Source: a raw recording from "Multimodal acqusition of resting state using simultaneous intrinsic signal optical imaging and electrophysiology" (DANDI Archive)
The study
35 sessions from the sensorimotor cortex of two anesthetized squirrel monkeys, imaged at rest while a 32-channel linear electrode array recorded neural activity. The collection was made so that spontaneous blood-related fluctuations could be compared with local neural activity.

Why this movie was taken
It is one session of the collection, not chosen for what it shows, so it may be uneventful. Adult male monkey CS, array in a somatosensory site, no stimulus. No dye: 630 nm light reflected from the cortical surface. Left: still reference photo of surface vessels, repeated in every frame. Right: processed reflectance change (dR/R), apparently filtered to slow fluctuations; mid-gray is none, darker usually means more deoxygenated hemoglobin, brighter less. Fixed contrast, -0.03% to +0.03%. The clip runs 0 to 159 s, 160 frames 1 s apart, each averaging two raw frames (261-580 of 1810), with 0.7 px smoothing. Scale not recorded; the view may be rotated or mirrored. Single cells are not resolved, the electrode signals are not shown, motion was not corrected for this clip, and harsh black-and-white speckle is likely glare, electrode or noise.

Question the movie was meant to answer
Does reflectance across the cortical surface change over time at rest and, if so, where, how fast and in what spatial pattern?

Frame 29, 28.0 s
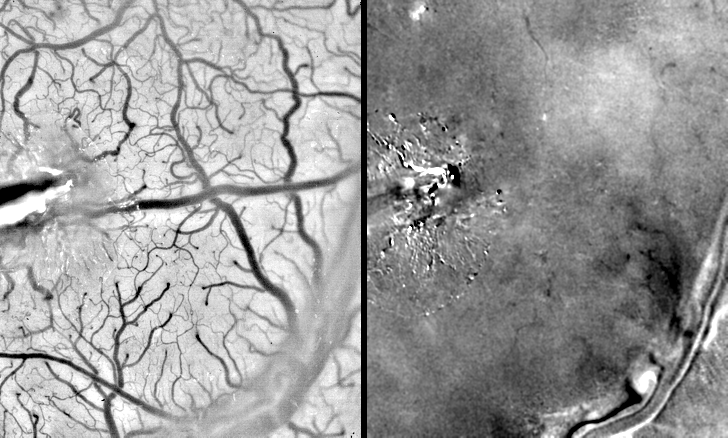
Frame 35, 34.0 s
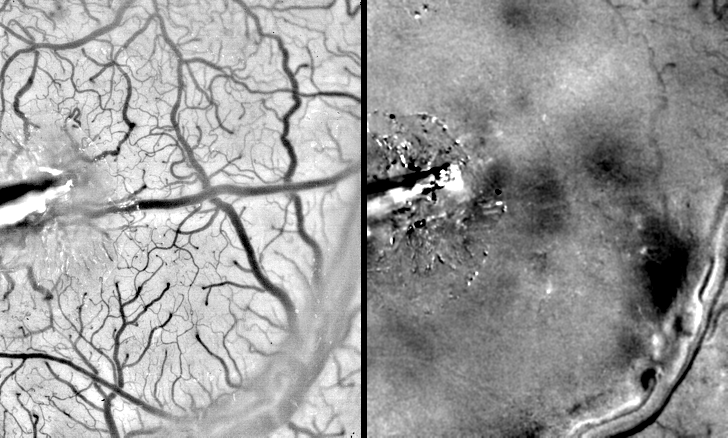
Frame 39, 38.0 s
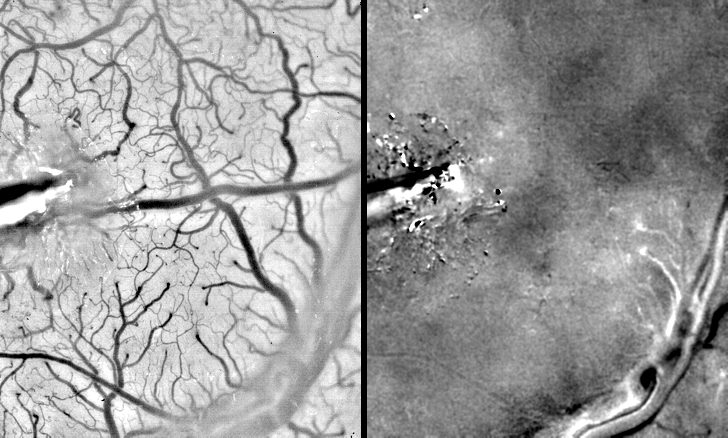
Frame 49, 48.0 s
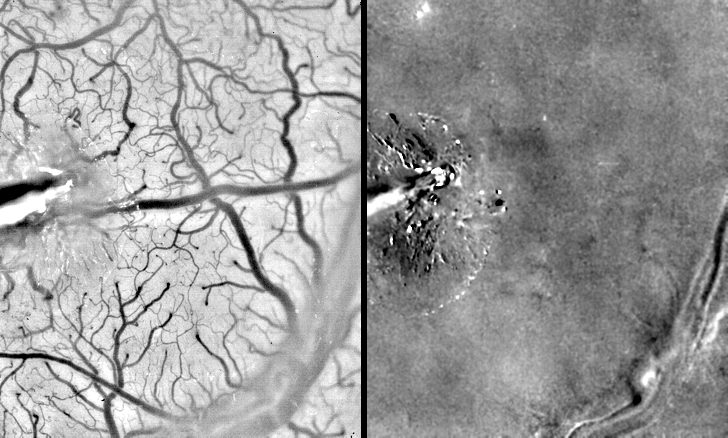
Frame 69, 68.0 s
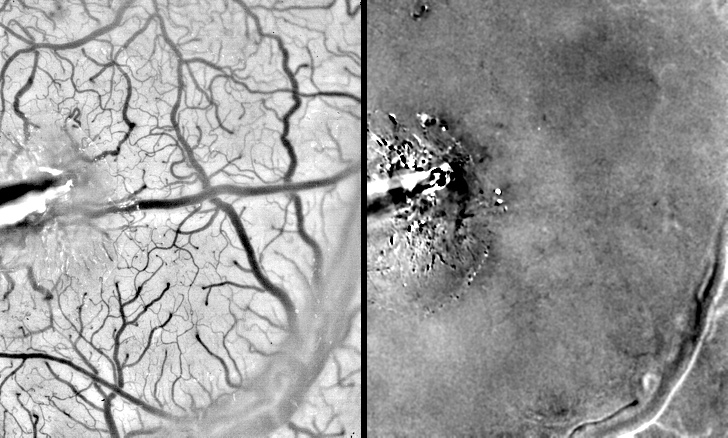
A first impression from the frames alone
Fine marginal vessels turn about a second before the tissue around them, both when darkening and when brightening. Seen: vessels darken before the broad patch at 26-28, 98-101 and 142-150 s. They brighten while tissue is still dark or neutral at 35-38, 106-109 and 151-157 s. The notes estimate a lead of about 0.9 s, or about 0.6 s with field-wide movement discounted, and no comparable lead at other vessels. Known: venules passively draining tissue should change with it or after it. Inference: filling and narrowing of these vessels could lead the local oxygenation change. If they are venous, this could mean a pressure or volume change entering from the outflow side. If they are arteriolar, it is the expected order, although the sign would then need explaining. Their identity is not established.

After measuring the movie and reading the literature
Two thin surface vessels change before nearby tissue
In one resting, anesthetized monkey, two thin surface vessels beside a large marginal vessel darkened and brightened roughly half a second to a second before the tissue around them, and a third less surely, but vessels in general did not lead and what drives the early change was not tested.

Three tests that would settle this could not be run: motion correction of the raw frames, vessel diameter, and a second wavelength or flow signal. One test that could be run, whether pale (presumably arteriolar) vessels lead more than dark ones, came out against the arteriolar reading as a rule: 3 of 18 pale and 4 of 18 dark vessel segments lead by more than 0.3 s.

What is seen is narrower. In three named episodes thin vessels beside the marginal vessel darken before the adjacent cortex and brighten while it is still dark. My first masks came from such frames and favoured a lead. With masks free of that pixel selection, two of three branches lead beyond the unselected sham range: 0.56-1.24 s for tree1 and 0.83-1.33 s for the lower branch. The third, tree2, gives 0.12-0.50 s, overlapping that range. Outside the named episodes tree1 drops to 0.38 s while the lower branch keeps 1.03 s. Across 43 matched crossings the vessel is earlier in 34 and later in 9, using the selected masks. Two of three dark veins do not lead consistently; one does, by 0.27-0.59 s.

Could processing make it? The movie averages two raw frames, is band-limited (nearly all tissue power below 0.11 Hz), clipped and is an excerpt of about 160 s from a longer recording. Averaging and a shared filter cannot by themselves make one vessel earlier than its neighbours, but they turn onsets into phase offsets and limit sub-second precision. Clipping halves tree1's lead. A proxy motion regression leaves the leads unchanged.

The mechanism is untested. Slow contraction and widening of small arteries remains the likeliest single account for these vessels (about 50%): they are pale, their signal is a symmetric line, and thin vessels elsewhere in this animal flip sign along their length. The sign is a difficulty, since dilation should later brighten tissue. A regional timing gradient is a real rival, because most leading segments, dark and pale, sit in the same corner. An outflow-side venous change is possible but weakly supported.

It is not general. Of five other movies one shows a clear similar lead, one is mixed, one lags or decouples, and two cannot be judged. Vessel pixels overall show no lead in any of the six.

The record does not report it. The nearest opened paper, PMC12361817, shows vasomotion arising in arterial walls and reaching veins 0.33 s later in awake mice. What remains is a local example in anesthetized monkey cortex, vessel type unknown.

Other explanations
A regional timing gradient or local wave near the margin, sampled by vessels and rings alike: about 15%. For: 6 of the 7 reference-only leading segments lie in the lower-right part of the field, dark as well as pale. Against: unselected shams 0.01 +/- 0.14 s, and tree1 leads tissue at every distance from 1-3 to 18-25 px (selected mask).

Venous change from the outflow side: about 12%. For: the vessels converge on the marginal vessel, and one dark vein also leads (0.27-0.59 s). Against: the named branches are pale, and dark vein R and the vein branch do not lead consistently. Flow direction unknown.

Selection of frames and masks: about 10% for the whole effect, and certainly part of its size. It explains much of tree2 and some of tree1, not the low branch.

Local motion or focus beside the pulsating marginal vessel: about 8%. For: strong paired edges there; low-branch profile less symmetric (even 419, odd 88). Against: regression leaves the lag unchanged, but this is a proxy on rendered frames; raw-frame correction could not be run.

Filtering or clipping: about 5%. A filter shared by all pixels cannot by itself create a vessel-only lag; clipping halves tree1 only.

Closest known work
PMC12361817 (opened, passages), the nearest: resting awake mouse laser speckle imaging, vasomotion strongest in arterial walls and reaching veins 0.33 +/- 0.58 s later. Same: spontaneous slow change, vessel-first order, sub-second scale. Different: mouse, awake, blood-flow index at 0.05-0.25 Hz, identified arteries, artery-to-vein delay. Left as new: only an individual example in anesthetized squirrel monkey reflectance, with vessel type unidentified.

PMC6099526 (opened, passages): human cortex slow oscillations with local phase variation and small vessels tied to particular regions. No vessel-before-tissue lead in the passages read.

PMC11931294 (opened, passages): awake mouse, locomotion-evoked early hemoglobin decrease in draining and meningeal veins before the arterial increase. Shows an early venous change can occur, but evoked.

PMC11023696 and PMC12159494 (not opened): vasomotion entrainment and travelling hemodynamic waves.

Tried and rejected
Vessels lead as a class: rejected; median pixel lag is -0.07 to 0.05 s in all six movies. Paler vessels lead: rejected, 3/18 pale against 4/18 dark and weak correlations. Vessel-minus-tissue against tissue: trees 2.34 s, r 0.58, p 0.04; low p 0.08; subtraction biases such lags, so not relied on. Propagation along tree1: non-monotonic and its last segments overlap the marginal vessel. The draft's 0.79-1.06 s with unselected shams: withdrawn as the main evidence because masks were chosen from lead frames.

